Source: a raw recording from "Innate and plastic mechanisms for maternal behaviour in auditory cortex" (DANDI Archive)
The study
Mouse pups away from the nest emit ultrasonic distress calls, and virgin females can learn to retrieve them while co-housed with a mother and litter. The authors image calcium in excitatory or inhibitory neurons of female auditory cortex during tones, recorded pup calls and calls morphed in tempo, to ask how much sensitivity to calls is innate and how experience and oxytocin shape it.

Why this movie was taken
This virgin C57BL/6 female was co-housed while slowed pup calls were played, and imaged 24 h after she first retrieved pups. Prototypical calls (those with the most common interval between syllables) were played during the recording; sound times are not stored. One grey panel: in vivo two-photon imaging of a calcium indicator (type not recorded) in excitatory neurons; a cell brightens as calcium rises with firing. The clip lasts 58.62 s (230 frames, about 0.26 s apart), from raw frames 347-580 of 1220. Each frame is a centred running mean of 5 raw frames (1.3 s), slightly smoothed, so brief events are blurred in time. Contrast is fixed; fine flicker is photon noise. Motion and bleaching are uncorrected. Scale not recorded; orientation may be rotated or mirrored. The excerpt was not chosen for its content and may be uneventful.

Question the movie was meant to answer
Do excitatory neurons in the auditory cortex of this co-housed female change in brightness while prototypical pup calls are played, and if so, which cells and when?

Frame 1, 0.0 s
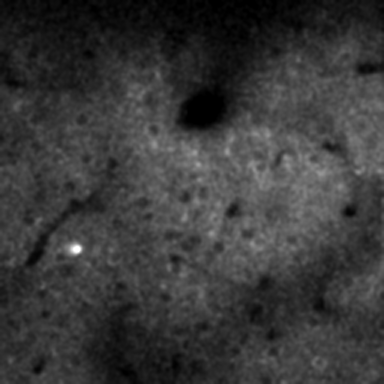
Excitatory neurons of the auditory cortex are at rest or weakly active here, embedded in a felt of their own dendrites and axons. That neuropil supplies most of the diffuse calcium-indicator glow. Vessels carry no indicator, so the large dark oval is probably a penetrating vessel and the dark branching streak a smaller one running in the plane. The small dark discs are probably unlabelled somata, nuclei that exclude the indicator, or capillaries in cross-section; a few faint rings, such as one near the lower edge, fit cytoplasmic labelling around a nucleus.

Sound reaches these cells through the thalamus and local recurrent circuits, while inhibitory neurons limit which cells fire. Spikes open voltage-gated calcium channels, and the indicator brightens, then fades over roughly a second as calcium is cleared. The experiment asks whether prototypical pup calls recruit particular cells in a female that has just begun retrieving.

One compact body beside the vessel streak far outshines everything else, with a dimmer shoulder on one side. It could be a neuron caught firing, or an overfilled, unhealthy cell with chronically high calcium; only a rise or decay will tell. No other soma clearly stands out from the neuropil, as expected if firing is sparse, though a dim baseline could hide modest activity.

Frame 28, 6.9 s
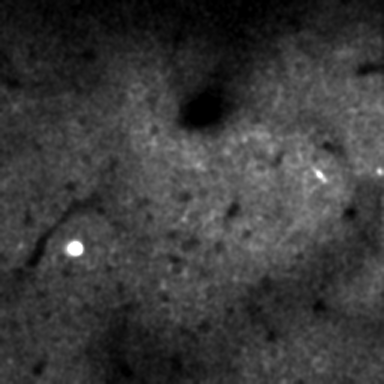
The bright neuron beside the vessel is probably firing in repeated bouts. Its signal swells within the first second, subsides with a smaller rebound near 3.3 s, reaches a small core by 4.6-5.6 s, then climbs again by 6.9 s. Such a rise and fall fits bursts of calcium entry followed by clearance, and argues against the constant overload I considered earlier, though a chronically high baseline may lie beneath it. Around 3.6 s and again now the dark discs blur or fade, so a small depth shift may be showing more of the cell. Movement alone is unlikely to explain the latest climb: the saturated core grew by only about a quarter during the earlier blur, but has nearly tripled since 5.6 s.

A thin, short process has also lit up across the field at about 6.7 s, in the same step as a spot near the edge of the field. Calcium entering one dendrite or axon that crosses the plane twice would explain the shared timing, and the same pair also brightens together in another recording of this animal. A bright process entering the plane is less likely. The neuropil shows no comparable general rise, so activity looks sparse; without sound times, none of it can be tied to calls.

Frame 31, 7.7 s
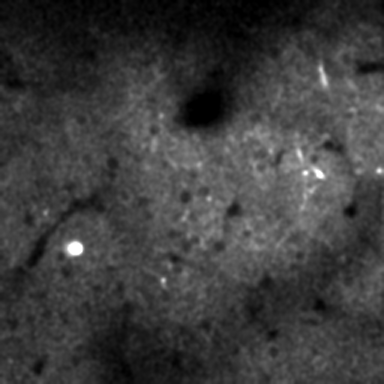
A burst of calcium is spreading through dendrites or axons across the whole field, the first sign of population activity. From 7.2 s a spot, a short streak and a thin branching process beyond the large vessel strengthen around the process that was already bright. A distant streak and several isolated spots elsewhere rise within the same half-second. The pieces beyond the large vessel probably belong to one branching neurite, carrying back-propagating spikes or local dendritic calcium. In another recording of this field they light up as one connected branch.

The neuropil rises with them, by about 7% on average at 7.7 s and more than 10% in the tissue around the distant streak, while the large vessel stays dark. Many fine axons and dendrites taking up calcium together would do this. Dark discs sharpen at the same time, so the plane is also shifting, but the earlier blur near 3.6 s brought no such neuropil rise. Movement probably adds to the change rather than causing it.

The bright neuron shrinks from its peak at 7.2-7.4 s and its dim shoulder returns, as calcium clearance would produce, though refocusing may help. No additional soma clearly brightens yet. Calls could drive such a shared event, and so could arousal or movement of the female; nothing here separates them.

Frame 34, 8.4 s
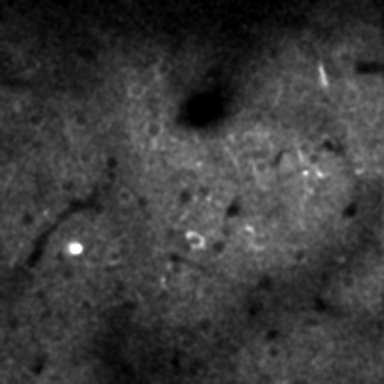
A second excitatory neuron is very probably firing, just after the wave of neurite activity. Its cytoplasm lights up as a broken ring around a dark nucleus in mid-field, faint at 7.9 s and stronger through 8.4 s. Spikes would admit calcium that this cytoplasmic indicator reports while the nucleus stays dim. A dark disc already lay about there at 7.7 s, so the nucleus may have been in the plane before its rim brightened, which favours firing. A smaller patch nearby brightens in step and is probably part of another soma.

The neuropil peaks at 7.7-7.9 s and is already falling by 8.4 s, while the distant streak and the branching neurite begin to dim and the bright neuron shrinks. Shared clearance fits this decline. Faint rings and thin processes still emerge elsewhere, so the plane is also shifting and could colour the changes.

The ring's lag of about half a second behind the neurites is what a soma recruited within the same network event might show, though the blurring in time makes the order approximate. If the ring fades while its neighbours stay in focus, firing gains further support; a link to calls remains untestable here.

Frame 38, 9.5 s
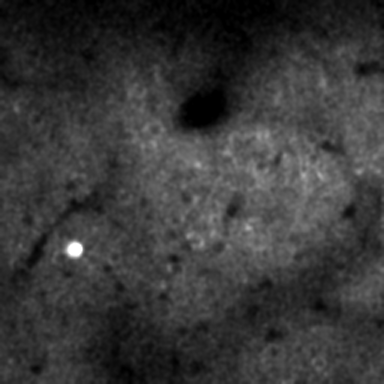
The network event is ending, and calcium is being cleared from the ring-shaped neuron and the neurites. The ring holds through 8.7 s, weakens by 9.0 s and is only a fragment by 9.5 s. The neuropil returns to its earlier level by about 9.2 s, and the dendrite cluster and the distant streak dim over the same second. Pumps and exchangers removing calcium after a shared burst would produce this common decline. Dark discs beside the ring are still fairly sharp at 9.0 s, so its first fall is not simply loss of focus. From 9.2 s nearby discs blur and the dark body above the cell smears, so the end of the fading is mixed with movement. A thin, faint process within the cluster by 9.5 s may be a fresh neurite entering the plane.

The bright neuron follows a different course. It stays compact until 9.2 s, then its saturated core nearly doubles by 9.5 s. The depth shift probably widens it, but pure blurring should spread the light rather than enlarge the saturated core, so a new burst is likely too.

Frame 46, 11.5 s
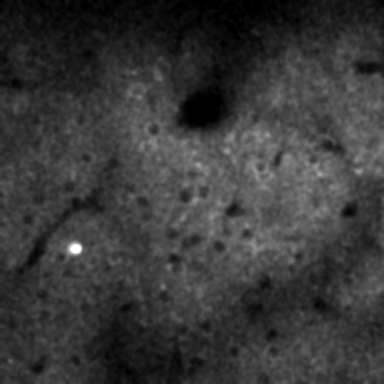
The tissue is probably settling back into an earlier plane, and this return helps the ring-shaped neuron's case. Its last bright fragment is gone by 10.2 s. By 10.8-11.5 s dark discs have sharpened about where it lay, with no bright rim, although the bright neuron is again nearly as compact as when the ring shone. If this is the same cell at a similar depth, its cytoplasmic calcium has fallen, as expected after a short burst and clearance. Part of the fading happened out of focus, so some uncertainty remains.

The bright neuron stays wide until 10.5 s, then shrinks by 11.3 s as nuclei or other unlabelled profiles reappear across mid-field and beside the large vessel. The abrupt first half of this fall coincides with refocusing and is probably partly movement. The core keeps shrinking to 11.5 s while the nuclei stay clear, which fits calcium clearance after the burst near 10 s. The remaining faint streaks across the vessel fade over the same interval, by clearance, refocusing or both. No new soma clearly starts firing here.

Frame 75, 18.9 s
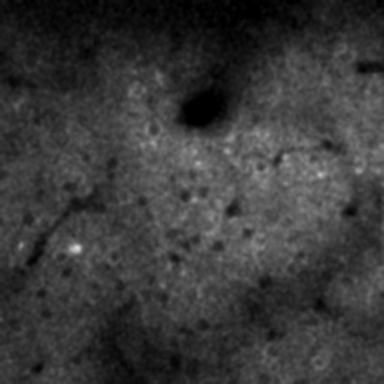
The bright neuron beside the vessel fires another burst and then clears a large calcium load. Its signal climbs from 11.8 s to a peak near 13 s while the mid-field discs stay sharp, a rise that movement does not explain. It is still strong at 14.1 s, drops sharply by 15.4 s and sinks unevenly to a dim, irregular patch by 18.9 s. The mid-field dark discs keep nearly the same arrangement at 11.5 and 16.4 s, yet the cell is far dimmer at the later time, so movement alone is unlikely to explain the loss either. Permanent calcium overload therefore cannot be the whole story. A fall lasting seconds suggests a heavy load or tapering spikes rather than one brief burst.

A small patch below the large vessel brightens by 15.1-15.4 s, becomes a diffuse disc at 16.4 s and weakens by 18.9 s, possibly a soma firing briefly. By then a thin vessel segment and faint rings have sharpened elsewhere, so some depth drift continues. The neuropil shows no general rise.

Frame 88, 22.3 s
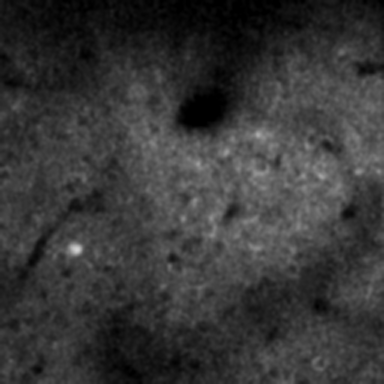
The bright neuron has probably finished most of its calcium clearance and is resting on a raised baseline. From 18.9 to 21.2 s it stays small and nearly steady, yet it still outshines every other soma. Its bursts may therefore ride on high resting calcium or heavy indicator expression.

By 22.3 s the cell looks rounder and broader, but its peak is no brighter, and the mid-field dark discs, sharp until 21.2 s, fade at 21.8 s and are mostly lost by 22.3 s. Tissue moving in depth, bringing a wider part of the cell into the plane, explains this better than a new burst.

The thin vessel segment had already faded by about 20.5 s, so the drift probably began earlier. A soma beside it shows a slightly clearer rim around 21.2-21.8 s, too modest a change to call firing. The neuropil shows no general rise, so there is no sign of a broad response to calls.

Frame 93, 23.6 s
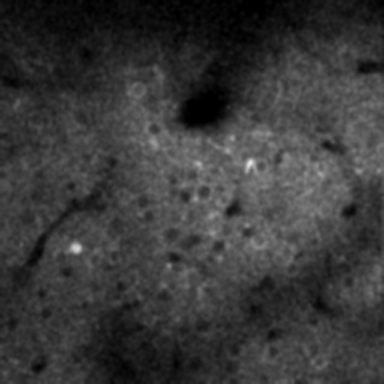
A mid-field excitatory neuron has probably become active, seen as part of its soma or the fork of its dendrites. An inverted-V structure beside a dark nucleus-like disc is absent at 22.8 s, appears by 23.0 s and strengthens through 23.6 s. About half of its rise comes in a single quarter-second step, as abrupt spike-driven calcium entry would give after blurring in time. A thin process appears below the large vessel at the same moment and may be one of its dendrites: in two other recordings of this field the same V lights up with processes running into it.

Movement accompanies the change. Dark discs return across mid-field over the same half-second and a faint soma ring beside the large vessel sharpens. But the V far outshines these returning structures, and I noted no such signal when the discs were sharp at 21.2 s, so depth change alone is a weak explanation.

The bright neuron becomes compact again without a brighter peak, supporting my view that its broadening at 22.3 s was movement. The neuropil shows no clear general rise.

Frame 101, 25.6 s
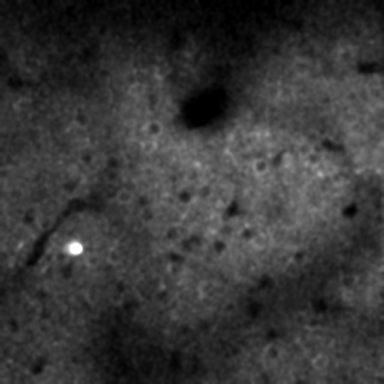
The neuron beside the vessel is very probably firing a new burst, and this is its clearest activity so far. It stays steady and slightly dim through 24.8 s, first saturates the display at 25.1 s, and by 25.6 s its saturated core has nearly quadrupled, while the mid-field dark discs and the vessel edge hold their shape and position. Most of the depth drift came before the jump, so movement is a poor explanation. Spikes opening calcium channels would produce this fast rise, which the running mean makes look slower than it was. The dim shoulder brightens too, so it may belong to the same cell. A burst on a raised baseline still leaves the cell's health uncertain.

The V-shaped structure is brightest at 23.8-24.1 s and gone by 24.8 s, although the nucleus beside it stays sharp within a faint ring. Calcium clearance after a brief burst fits this best. The thin process below the large vessel fades with it, as a dendrite of the same neuron would, though residual drift may contribute.

No other soma or the neuropil joins the burst, so it looks like one cell's activity, with no testable link to calls.

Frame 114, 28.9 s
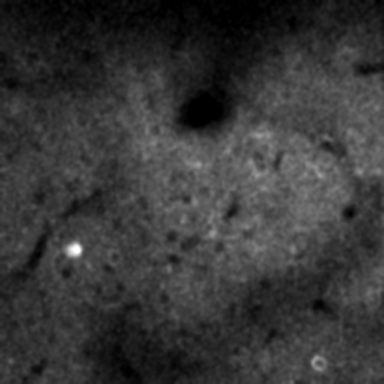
The bright neuron is probably ending its burst and clearing calcium. Its signal stays saturated from 25.6 to 27.1 s, so the true peak is hidden. By 27.9 s the saturated core has shrunk while many mid-field nuclei or other unlabelled profiles remain sharp, which favours real decay over movement. By 28.9 s the core is smaller still but the shoulder looks broader. Dark discs are fading and the vessel streak breaks apart by then, so drift is probably exposing more of the cell or a neighbour.

A small spot in mid-field flares at 26.1 s, holds through 27.1 s and is faint by 27.9 s, while nearby discs persist. This could be a local calcium event in a dendrite or axon, though slight drift could also move so small a structure.

A soma near the lower edge probably fires: its cytoplasmic ring is faint at 28.4 s and jumps to about three times that contrast by 28.7-28.9 s. The rise coincides with a focus change, but the same soma stayed faint during the similar blur at 22.3 s, and its whole ring brightens around a dark nucleus. Spikes admitting calcium explain this better than movement. No general neuropil rise suggests a population response.

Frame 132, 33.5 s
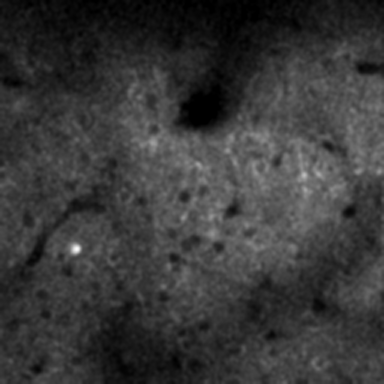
The bright neuron is probably clearing the calcium from its burst, with a small interruption. Its signal and shoulder shrink quickly through 29.7-30.5 s, it brightens modestly at 32.0-32.8 s, then falls below saturation as a compact core by 33.5 s. A few extra spikes could explain the rebound, but sharpening nuclei and the vessel streak show that the tissue is still settling, so I would not call it a second burst.

The ring-shaped soma near the lower edge now looks more like a neuron that fired briefly. Its rim stays bright through 29.7 s, has nearly vanished by 30.5 s, and persists as a faint ring at 33.5 s. Seeing the ring still there but dim favours calcium clearance over complete loss from the plane, though depth drift remains possible.

By 33.5 s beaded, thin processes brighten beyond the large vessel while the mid-field nuclei hold their pattern, perhaps through dendritic or axonal calcium entry. The neuropil does not rise broadly, so activity remains sparse.

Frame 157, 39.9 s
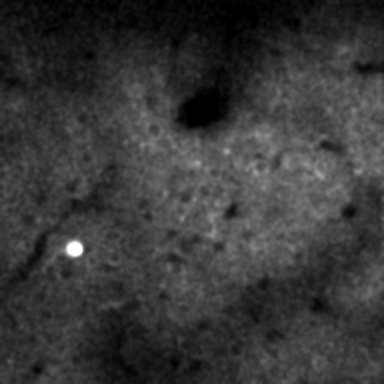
The neuron beside the vessel is very probably firing another strong burst. Its calcium stays low and roughly steady from 34.6 to 39.2 s, above neuropil level, then jumps within about a second to a broad, saturated disc by 39.9 s. The core is already saturating at 39.4 s, before the mid-field nuclei and the vessel streak blur, so a depth shift may add to its later width but does not start the rise. The similar blurring at 22.3 s broadened the cell without raising its peak. The faint extension on one side could be a proximal dendrite or part of a neighbour.

Large signals near 13, 26 and 39.9 s are about 13 s apart, but the earlier bursts near 1, 7 and 10 s do not fit that spacing. Irregular bursting is therefore more likely than a fixed rhythm, and sound times would be needed to test either.

The beaded process beyond the large vessel becomes a nearly continuous line at 34.6 s, breaks up over the next second and is gone by about 36 s, while many nuclei stay visible. It lies where a branch brightened at 7.7 s, so a second calcium event in the same neurite is likely. No other soma or general neuropil rise joins the burst.

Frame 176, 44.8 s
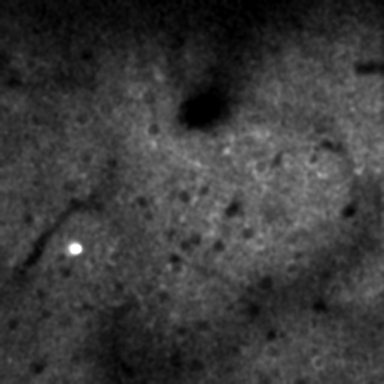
The neuron beside the vessel probably fires again before it has cleared the last burst. Its saturated core holds its width through 40.7 s and shrinks sharply by 41.5 s. Nuclei and the vessel streak are only then starting to sharpen, so returning focus probably exaggerates this first fall. The core stays small at 42.5 s, re-expands by 43.3-44.0 s while the mid-field nuclei remain clear, and has shrunk again by 44.8 s. Fresh calcium entry explains this second rise better than movement, though saturation hides its size. Two events only about 4 s apart argue further for irregular bursting.

A soma below mid-field shows a faint cytoplasmic crescent beside its dark nucleus around 42.5-44.0 s, but it sharpens with its neighbours, so I read it as anatomy coming into the plane. The neuropil stays level through the burst and no other soma brightens convincingly, so there is still no sign of a population response with it.

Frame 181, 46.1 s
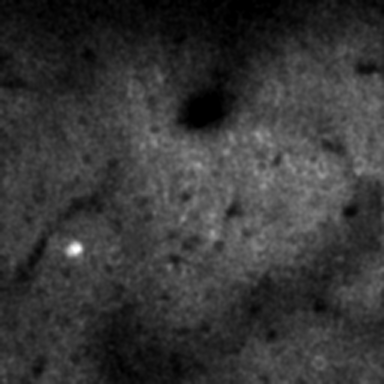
The bright neuron holds a moderate calcium load while the tissue drifts in depth. Its saturated core shrinks slowly until about 45.6 s, then contracts to a small spot by 46.1 s as the shoulder beside it becomes more distinct. Over that contraction the whole bright patch keeps almost the same width, and mid-field nuclei and other dark profiles fade from 45.1 s while the vessel streak breaks up. Similar drifts at 22.3 and 28.9 s widened the cell while dimming its core. The sudden loss of the core is therefore mostly the plane leaving the brightest part of the cell, with slower clearance probably continuing beneath it. The shoulder may be a deeper or shallower part of this soma, or a neighbour.

A thin process ending in a spot shows up in mid-field from 45.1 s, and a small patch near it strengthens by 45.6-46.1 s. Both appear as the nuclei blur, so I read them as neurites of an adjacent layer rather than new firing. The neuropil shows no general rise; it dips by a few per cent at 46.1 s, as it did in the earlier drift at 22.3 s.

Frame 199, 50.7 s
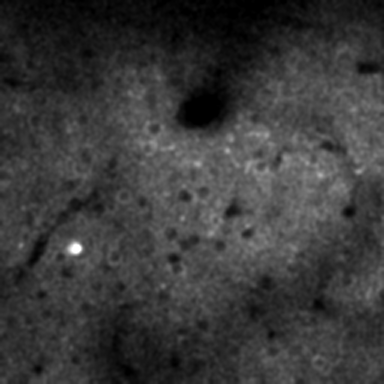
The neuron beside the vessel has probably fired again, with movement exaggerating the start of the rise. It sinks to a small, dim core at 46.8-47.6 s as the nuclei sharpen, swells at 48.4 s just as they blur, and becomes a broad saturated disc at 49.1 s while focus is already returning. It contracts by 49.9 s, and its saturated core enlarges slightly by 50.7 s. The better test is between similarly sharp moments: with the mid-field nuclei clear at both 47.6 and 50.7 s, the core is brighter at the later time, so added calcium is more likely than depth change alone. The shoulder shrinks as focus returns and reappears as it is lost, supporting my view that its growth at 46.1 s was movement.

Several somata now show faint cytoplasmic rings around dark nuclei, and none brightens convincingly. These well-resolved cells are probably quiet or weakly active. A mid-field spot near 49.9 s weakens by 50.7 s, possibly a small neurite event or residual drift. The neuropil shows no general rise.

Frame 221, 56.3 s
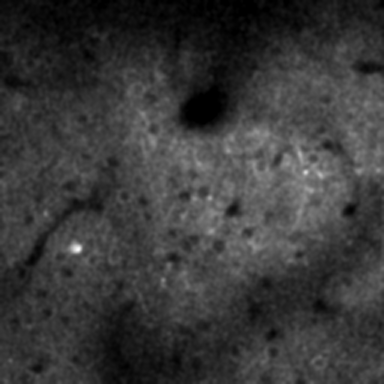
The neuron beside the vessel is probably clearing its latest calcium load. Its core stays broad and saturated through 52.5 s, drops by 53.5 s and sinks to a dim, uneven patch by 55.3-56.3 s. The mid-field nuclei keep nearly the same arrangement throughout, so real decay is more likely than loss of focus. The plateau may mean firing continued after 50.7 s, though saturation hides any change at the top. The cell still outshines every other soma, again fitting a raised baseline.

By 56.3 s a group of thin neurites and a bright spot light up beyond the large vessel, absent at 55.3 s. They lie where the branching neurite brightened at 7.7 s, and some of the same isolated spots elsewhere in the field return with them. Calcium entering the same set of neurites again is the likeliest reading, though a nucleus-like disc emerging beside them shows that the plane also shifts slightly. One soma nearby shows a clearer ring at 54.5 s that soon weakens, too modest to call firing. The neuropil is up by only about 1%, within its usual fluctuation and far below its rise at 7.7 s.

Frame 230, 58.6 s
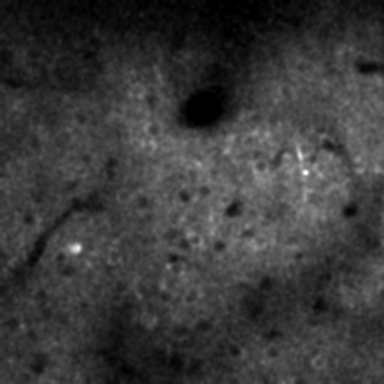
The same sequence seen near 8 s is playing again on a smaller scale: neurites first, then a soma. The branching neurite beyond the large vessel dims from 57.1 to 57.9 s, then its streak and spot rise to their brightest of this episode at 58.6 s, with a fainter segment lined up below them, while the nucleus-like disc and small vessel nearby hold their shape. That makes fresh calcium entry into this dendrite or axon likely. The isolated spots that lit with it near 56.5 s do not return.

The mid-field soma that lit up as a ring at 8.4 s very probably fires again. Its cytoplasmic ring emerges at the same place by 57.3 s, stands out at 57.9-58.1 s and is only partly faded at 58.6 s, while neighbouring nuclei stay recognisable. At its peak it is well under half as strong as before. It again peaks about a second after the first neurite signal, which hints that these elements share input or connections, though two repeats, with the plane at a similar depth both times, are few.

The neuron beside the vessel stays on its raised baseline without a new burst. Across the clip it changes most often and most strongly, while the other cells and neurites take part in brief, sparser events. Without sound times, none can be assigned to pup calls.

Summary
Auditory cortical excitatory neurons receive sound-driven input through the thalamus and local recurrent circuits, while inhibition limits firing. Spikes admit calcium, which brightens the indicator until pumps and exchangers clear it. Most activity here is sparse and dominated by one neuron beside the small vessel. It fires in irregular bursts, with peaks near 1.3, 7.3, 10, 13, 26, 40.3, 43.8, 49 and 51.7 s, sinking to a raised baseline from 18.9 to 24.8 s, 34.6 to 39.2 s and after 55.3 s. Depth shifts probably exaggerate the peaks at 7.3, 10 and 49 s. The main exception to sparseness comes at 7.2-8.4 s: a branching neurite beyond the large vessel, a distant streak and scattered spots light up together, the neuropil rises by about 7-8% across the field, and a mid-field soma follows as a ring peaking at 8.7 s. Some of the same neurites and the same soma brighten again, more weakly and without a clear neuropil rise, at 56.3-58.6 s. The branching neurite is also active at 33.5-35.6 s. Other brief events include a neuron or dendritic fork in mid-field at 23.0-24.3 s and a soma near the lower edge at 28.7-29.7 s.

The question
The movie answers this partly. Several excitatory neurons change brightness during the recording. The clearest evidence is the bright neuron's jump from 24.8 to 25.6 s, with neighbouring nuclei and vessel edge stable; its rise from 11.8 to 13 s and decay from 50.7 to 56.3 s support it. The mid-field ring soma, active near 8 and 58 s, the mid-field fork and the lower soma very probably change too. One coordinated event, at 7.2-8.4 s, reaches the neuropil across the field. Depth drift overlaps it but is an unlikely sole cause, because the other shifts leave the neuropil unchanged or slightly dimmer. Whether pup calls drive any of these changes is not answered at all, because sound times are missing. Other recordings of this field, with other call sets, contain similar bursts and neurite events, so they are not unique to the prototypical calls. With no silent period for comparison, the role of experience also remains open.

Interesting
1. The dominant neuron looks solid even below saturation at 58.6 s, whereas its neighbours show dark nuclei, and it is also the brightest cell in two other recordings of this field. In cultured cortical neurons, nuclear filling with GCaMP accompanies overexpression and disturbed calcium handling (PMC5904127). That is possible here, but an off-centre focal plane could also hide the nucleus. Alternatively, in mice trained on sounds about 5% of superficial auditory cortical neurons answer the learned sound with prolonged high-rate bursts (PMC7459331), and this could be such a cell. Both are guesses, low confidence. A depth stack, unsaturated raw traces and sound-aligned trials would separate them.

2. Neurites, neuropil and a soma rise in sequence near 8 s, and many of the same neurites and that soma repeat about 49 s later. This may be a recurring assembly sharing input; moderate confidence that the elements are active together, low for the cause, because the plane lay at a similar depth both times. In mouse visual cortex, neuropil calcium fluctuations are coherent over at least 200 µm and depend on brain state (PMC5519560), so arousal could produce the event as readily as a call. Sound times, pupil and movement records would test it.

3. Depth shifts recur, and several bursts overlap them, although the bursts at 11.8, 25.1 and 39.4 s begin in a stable plane. The female's movement or arousal might shift the brain and change firing together. This is a guess, with low confidence. Tracking movement, with a calcium-insensitive reference signal, would test it.

